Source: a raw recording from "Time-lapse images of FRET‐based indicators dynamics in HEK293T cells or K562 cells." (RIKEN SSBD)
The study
Clustered protocadherins are cell-surface adhesion proteins involved in neuronal self-recognition. The authors put a FRET donor or acceptor into the protocadherin ectodomain and test for FRET at contacts between cells. The collection compares original with optimized linkers, and matched with mismatched protocadherin pairs.

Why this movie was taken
It is one of several recordings of the matched γB2 pair with original (pre-optimization) linkers. Two separately transfected populations of live human HEK293T cells were mixed and imaged 24 h later. One expresses mouse γB2 with mTurquoise2 (donor) in EC1, the other γB2 with Venus (acceptor) in EC5; both lack the intracellular domain. Top, cyan: donor, 405 nm excitation. Bottom, yellow: acceptor excited directly at 515 nm, not a FRET channel. Both panels show the same 27.6 x 7.2 µm field in one confocal plane (60x): 60 frames, about 1.04 s apart, 0 to 61.4 s. Between frames 10 (9.4 s) and 11 (10.6 s), a full-power 515 nm pulse was aimed at an undrawn 2.8 µm circle, about 19% from the left and 54% from the top of each panel, to bleach Venus. Lightly smoothed, enlarged 3x; fixed contrast per channel, no drift or fading correction.

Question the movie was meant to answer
Does donor or acceptor brightness change at the contact after the pulse, where, and how does it evolve afterwards?

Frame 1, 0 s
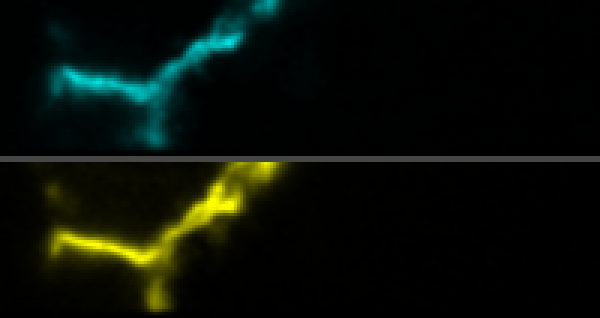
Two HEK293T populations, one making γB2 with mTurquoise2 in EC1 and the other γB2 with Venus in EC5, meet here at an adhesive contact. In structural studies of clustered protocadherins, matching molecules on opposing cells bind antiparallel through EC1 to EC4, while membrane-proximal domains support pairing within one membrane. That arrangement should bring the donor's EC1 close to the partner's EC4–EC5 region, perhaps near enough for FRET. Both proteins lack the cytoplasmic domain, so the assay mainly tests ectodomain recognition.

Before the pulse, both proteins are concentrated along the same narrow, branched border, with little signal in the adjoining cell interiors. This fits γB2 accumulating in apposed membranes through trans binding, although overlap at this resolution cannot prove molecular contact. Density is uneven: the arm running down from the junction is weaker in both channels, and Venus is especially strong where the oblique arm forks. Membrane folding or tilt could add to such bright patches.

The pulse will destroy Venus on the arm to the left of the junction. If mTurquoise2 is now losing energy to Venus there, it should brighten locally as Venus dims. Later Venus return would report exchange of γB2 along the membrane; little return would suggest a held, slowly exchanging lattice.

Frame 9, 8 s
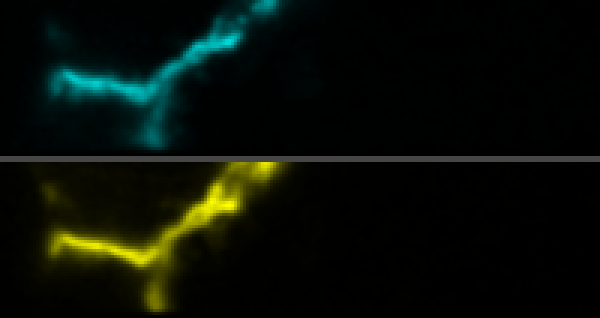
The γB2 contact is essentially at steady state over these 8 s. The junction, its left arm and the forked oblique arm keep their shape, and both mTurquoise2 and Venus stay concentrated along the same border. The dense patches neither spread nor move along the membrane. That suits γB2 held in a stable adhesive zone, but does not prove it: individual molecules could be exchanging continuously without altering the overall pattern.

Venus looks slightly dimmer along the brightest stretches, most likely from bleaching by repeated scanning, with no clear local rise in donor to match. The weaker lower arm shifts slightly in outline, probably because the membranes flex or tilt through the focal plane.

This interval supplies the pre-pulse baseline. A sharp Venus loss confined to the left arm near the junction, with donor brightening at the same place, would stand out against it. Steady donor brightness alone cannot show whether FRET is already occurring.

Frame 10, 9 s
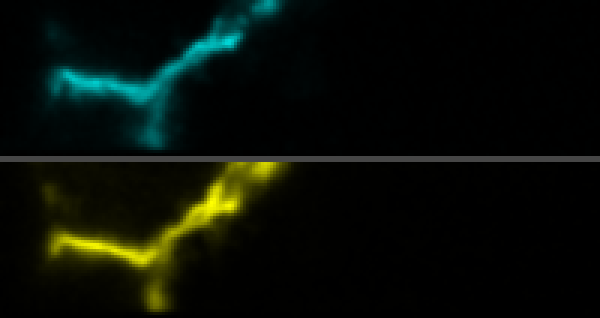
The γB2 contact shows no resolvable change in this last second before the pulse. Both mTurquoise2 and Venus keep the same distribution through the junction, its left arm and the forked oblique arm, and the small differences along the edges and in the weaker lower arm are no larger than frame-to-frame flicker. Venus on the left arm is still continuous and bright, so the acceptors there have not yet been destroyed.

This is therefore the local reference for the pulse. Because the contact barely moves within a second, a sudden Venus gap on the left arm in the next frame could be put down to bleaching rather than to membrane flexing or γB2 redistribution. The donor on that same stretch is the key readout: if mTurquoise2 is passing energy to nearby Venus, it should brighten there and not on the oblique arm, which can serve as an internal control.

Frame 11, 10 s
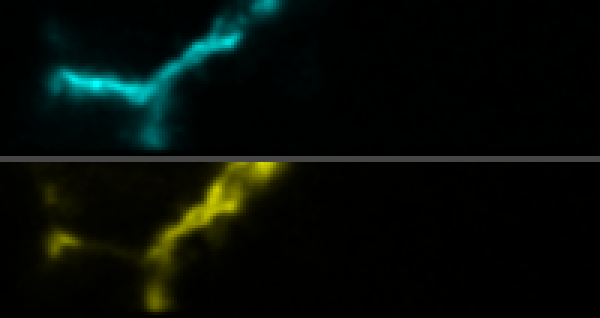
The pulse has destroyed about 90% of the Venus on the left arm, and the mTurquoise2 facing it has brightened by about 19%, as expected if γB2 donors there were passing energy to Venus on the opposing cell. Venus collapses to a faint thread between the arm's outer end and the junction. The donor gain is largest mid-arm and shrinks toward both ends in step with the local Venus loss. The contact has not moved, and loss of focus or protein would have dimmed both labels.

The oblique arm is the comparison: its donor changes by only a few percent. Its Venus dims by 10–20% and the arm's surviving outer end by about 30%, probably through stray pulse light, with some exchange of bleached molecules possible.

Because the two fluorophores were expressed in separate populations, this favours trans FRET, with EC1 of one γB2 near EC5 of its partner. Two light artefacts could contribute. Bleached YFP can sometimes become donor-like, and CFP and Cerulean without any YFP have gained about 10–15% after YFP-excitation light (PMC3072413). The oblique arm cannot exclude either, since it missed the full pulse; acceptor-only and donor-only cells would test them.

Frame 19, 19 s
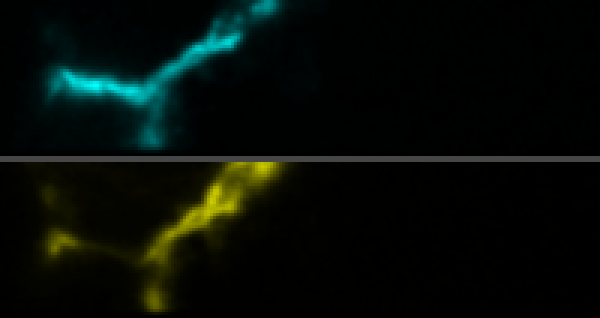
The γB2 contact holds its post-pulse state for about 9 s, with very little Venus returning to the bleached left arm. The thread rises from about 10% to 12% of its starting brightness within two seconds and then stays flat, perhaps a small Venus fraction leaving a dark state or a few mobile molecules. The labelled outer end and junction keep their borders instead of spreading inward. A freely diffusing membrane protein would probably have begun to fill a gap of about 3 µm in this time, so most γB2 here seems held in place, plausibly by trans binding combined with cis assembly. Slow exchange could still be hidden by the mild scan bleaching of Venus elsewhere.

mTurquoise2 stays bright along the same arm, while the oblique arm's donor remains near its earlier level. That is expected if donors stay unquenched as long as the facing acceptors are dark, even if some donors move. The persistence argues against a brief dark state for most of the Venus, but a stable, immobile photoproduct remains possible.

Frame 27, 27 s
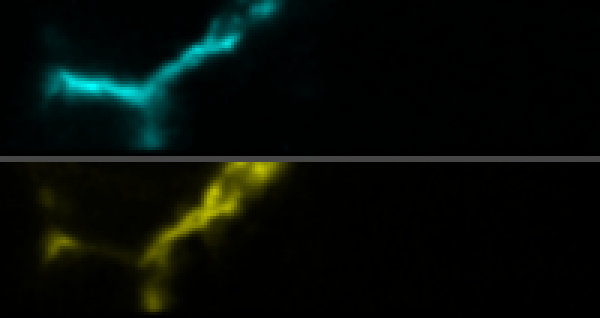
The bleached stretch of the γB2 contact remains almost unrepaired about 17 s after the pulse. Venus on the left arm is still a faint thread, and the gap's edges at the outer end and junction have neither advanced nor blurred. Edges this sharp put effective γB2 mobility along the contact below about 0.01 µm²/s, far slower than most freely diffusing membrane proteins. The pulse probably also bleached membrane above and below this plane, which would delay filling of the gap but would not keep its edges sharp. Slow mobility still does not by itself prove a trans/cis lattice.

mTurquoise2 on that arm stays bright with no clear decline, as expected while the acceptors opposite remain dark. This says little about donor mobility, since a newly arriving donor would also find no working Venus to quench it.

The lower arm weakens by several percent in both labels. Its Venus falls about as fast as on the oblique arm, which fits scan bleaching; its donor loss is more like membrane tilting out of focus than a FRET change.

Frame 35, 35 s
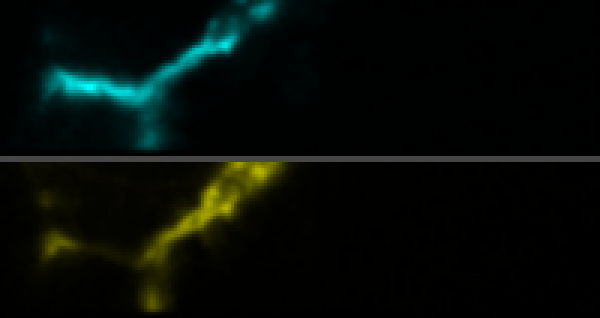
The γB2 contact is still in its post-pulse state about 25 s after bleaching, with no resolvable recovery. Venus on the left arm remains a faint thread, and the outer end and junction have not filled the gap, so the adhesive zone still exchanges little γB2 along its length. The facing mTurquoise2 stays bright, consistent with lasting loss of its acceptors. The whole border has slid about a quarter of a micrometre since the start, both labels together, through cell movement or sample drift, and the gap has travelled with it.

Venus fades in the unpulsed regions too: the outer end and oblique arm have lost about one seventh of their brightness since the pulse, most simply from repeated scanning. A small return on the left arm would therefore have to be judged against these dimming neighbours. This fading could also slowly unquench donors outside the pulse, but the oblique arm's mTurquoise2 shows no sustained general rise; the effect may be too small to see or offset by donor bleaching.

The fork of the oblique arm changes shape subtly in both labels, probably through membrane flexing, so its local brightness is a poor FRET readout.

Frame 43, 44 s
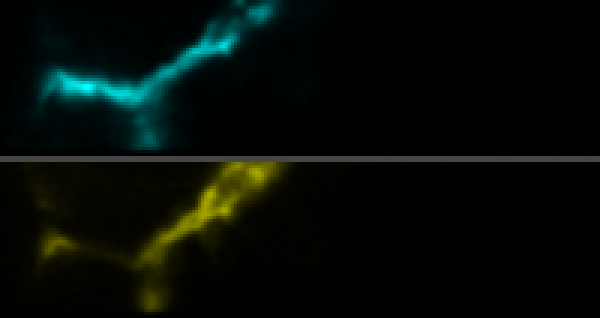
The γB2 contact still shows no resolvable repair about 34 s after the pulse. Venus on the left arm remains a faint thread, and the gap keeps its width and sharp edges even though the whole border, both labels together, has now slid almost 0.4 µm since the start. With twice the waiting time of the 27 s note, the limit on effective mobility along the contact tightens to about 0.005 µm²/s. This fits γB2 held by its binding partners, though the movie cannot separate trans from cis contributions.

mTurquoise2 on the same arm stays bright, so the donors there show no sign of being quenched again. That agrees with the lack of fresh Venus, but a stable photoproduct would look much the same.

Just below the junction, the lower arm's donor leans about 0.3 µm toward the pulsed arm relative to the rest of the border, without clearly narrowing, probably from membranes flexing there rather than a change in FRET.

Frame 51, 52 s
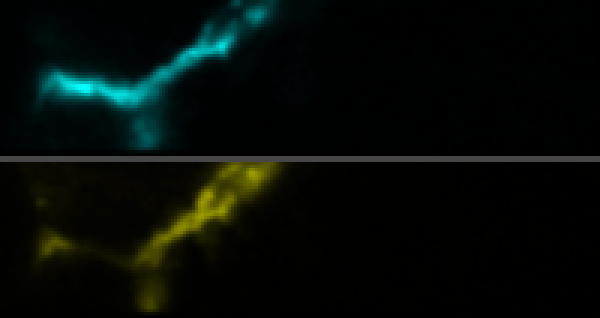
The γB2 contact stays in its post-pulse state about 42 s after bleaching. Venus on the left arm is still a faint thread, and its labelled neighbours at the outer end and junction have not crept inward, so γB2 is still not visibly redistributing along the membrane. The border as a whole has slid nearly half a micrometre since the start and the gap has moved with it. Venus is slightly dimmer at the outer end and on the oblique arm, as expected from continued scan bleaching, which leaves fewer bright molecules to report any slow exchange.

mTurquoise2 stays bright on the left arm, and this bright stretch has not spread up the oblique arm, where Venus remains. Local loss of acceptors would keep the effect confined this way, but so would a photoproduct carried on equally immobile γB2.

Just below the junction, the lower arm's donor spreads from about 1.5 to 2.2 µm wide, broader than at any earlier time, and its peak drops by about a quarter. Venus there stays narrow. Donor-bearing membrane probably tilts or folds locally; dimming through restored FRET would not widen it.

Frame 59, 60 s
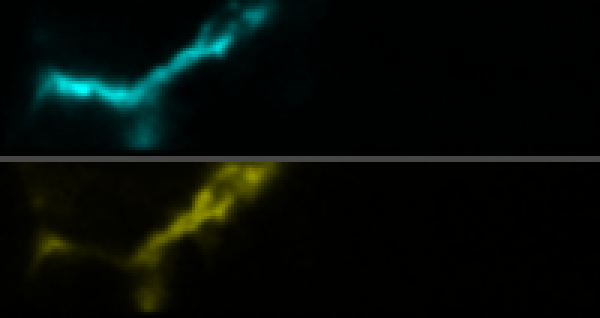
The γB2 contact ends the recording much as the pulse left it, with no resolvable Venus recovery about 50 s after bleaching. The left arm remains a faint thread between its labelled outer end and the junction. The outer end has lost about a third of its Venus since the pulse without feeding signal inward, which fits scan bleaching better than γB2 spreading into the gap. The border has slid a little over half a micrometre in all, both labels together, carrying the gap along.

mTurquoise2 stays about 19% above its starting level along the left arm, with no drop that would suggest renewed quenching. The answer to the movie's question is therefore a prompt donor rise confined to where Venus was lost, followed by a plateau. The simplest reading is trans FRET between matched γB2 in a slowly exchanging adhesive zone. This experiment alone gives neither binding lifetime nor specificity: partners could unbind and rebind locally, unseen because the acceptors there are dark. Donor-only and acceptor-only cells would test for light artefacts and mismatched pairs for specificity, but none of these would measure lifetime.

The lower arm's donor stays broad and dim below the junction, probably still tilted.

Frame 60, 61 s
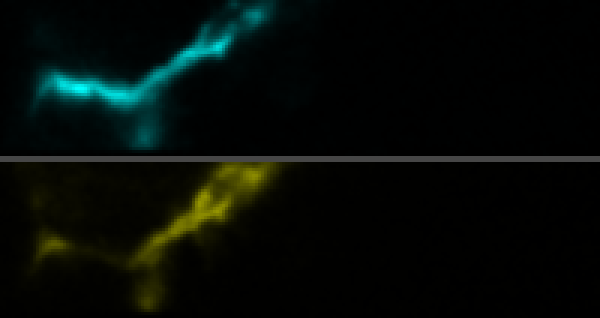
The γB2 contact does not visibly change in this last second. Venus on the left arm remains a faint thread about 51 s after the pulse, and the facing mTurquoise2 stays bright. Slight differences in the lower arm and along the fork of the oblique arm are no larger than earlier flicker, so they indicate neither γB2 movement nor a change in FRET.

The movie therefore ends on the plateau, with the donors still apparently unquenched and too little γB2 exchanged along the membrane to restore bright acceptors.

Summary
Two HEK293T populations meet at a branched border where γB2 carrying mTurquoise2 (EC1) or Venus (EC5) accumulates, with little signal in the cell interiors. In structural work, matching protocadherins bind antiparallel through EC1–EC4 (PMC5106212), which could bring donor and acceptor within FRET range. From 0 to 9 s the pattern held, with slight Venus fading. By 10 s the pulse had destroyed about 90% of the Venus along about 3 µm of the left arm, and mTurquoise2 there had brightened by about 19%. The oblique arm kept 80–90% of its Venus and showed little donor change.

Through 61 s the Venus gap stayed open and its donor stayed bright, while Venus elsewhere lost a further quarter to a third, probably through scanning. The gap's edges stayed sharp, which puts γB2 mobility along the contact at no more than a few thousandths of a µm²/s, probably because trans and cis binding hold it.

The whole border slid slightly more than 0.5 µm in both channels, through cell movement or sample drift. The gap travelled with it, so γB2 did not visibly mix.

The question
Donor and acceptor both change, at the same place and in opposite directions. Between the 9 s and 10 s frames, Venus collapses on the left arm as mTurquoise2 rises there, most mid-arm and less toward the ends, in step with Venus loss. A plateau follows: Venus edges up from 10% to 12% within two seconds and no further, and the donor does not fall. Venus also dims outside the target, without a comparable donor rise.

The movie answers where and how brightness changes clearly. It answers the cause only partly. Trans FRET between matched γB2 is the simplest explanation. A Venus photoproduct, or direct brightening of the donor by the pulse as reported for CFP and Cerulean (PMC3072413), is not excluded here. In other recordings from this dataset, similar Venus loss raised the donor by 16–21% with original linkers (three movies, this one included) but 36–49% with optimized ones (three movies). That dependence favours FRET, since an artefact of the light alone should not follow the linker. The movie gives no calibrated FRET efficiency, specificity or binding lifetime.

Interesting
1. Both labels line all three arms. If three singly labelled cells met here, two would share a label, so one arm should lack the other. The border may instead be two interlocked or folded membranes, or a cell may carry both labels, which would also allow cis FRET. Moderately sure of the pattern, unsure of the cause. Test: z-stacks with a cytosolic marker for each population.

2. γB2 barely exchanges although it lacks its intracellular domain, and losing that domain may even help. In HEK293 cells the related γB4 forms an ordered zigzag at contacts only without it; the full-length protein looks irregular (PMC11830823). Fairly sure of the slow exchange, less of the reason. Test: compare bleaching recovery for full-length γB2, for trans- and cis-interface mutants, and at free membrane.

3. The oblique arm's fork changes outline, and from about 50 s the donor below the junction broadens and dims while Venus there stays narrow, yet the gap persists. Membranes may flex while γB2 stays bound, or simply tilt through focus. Low confidence. Test: fast z-stacks with a membrane dye, with and without actin inhibition.

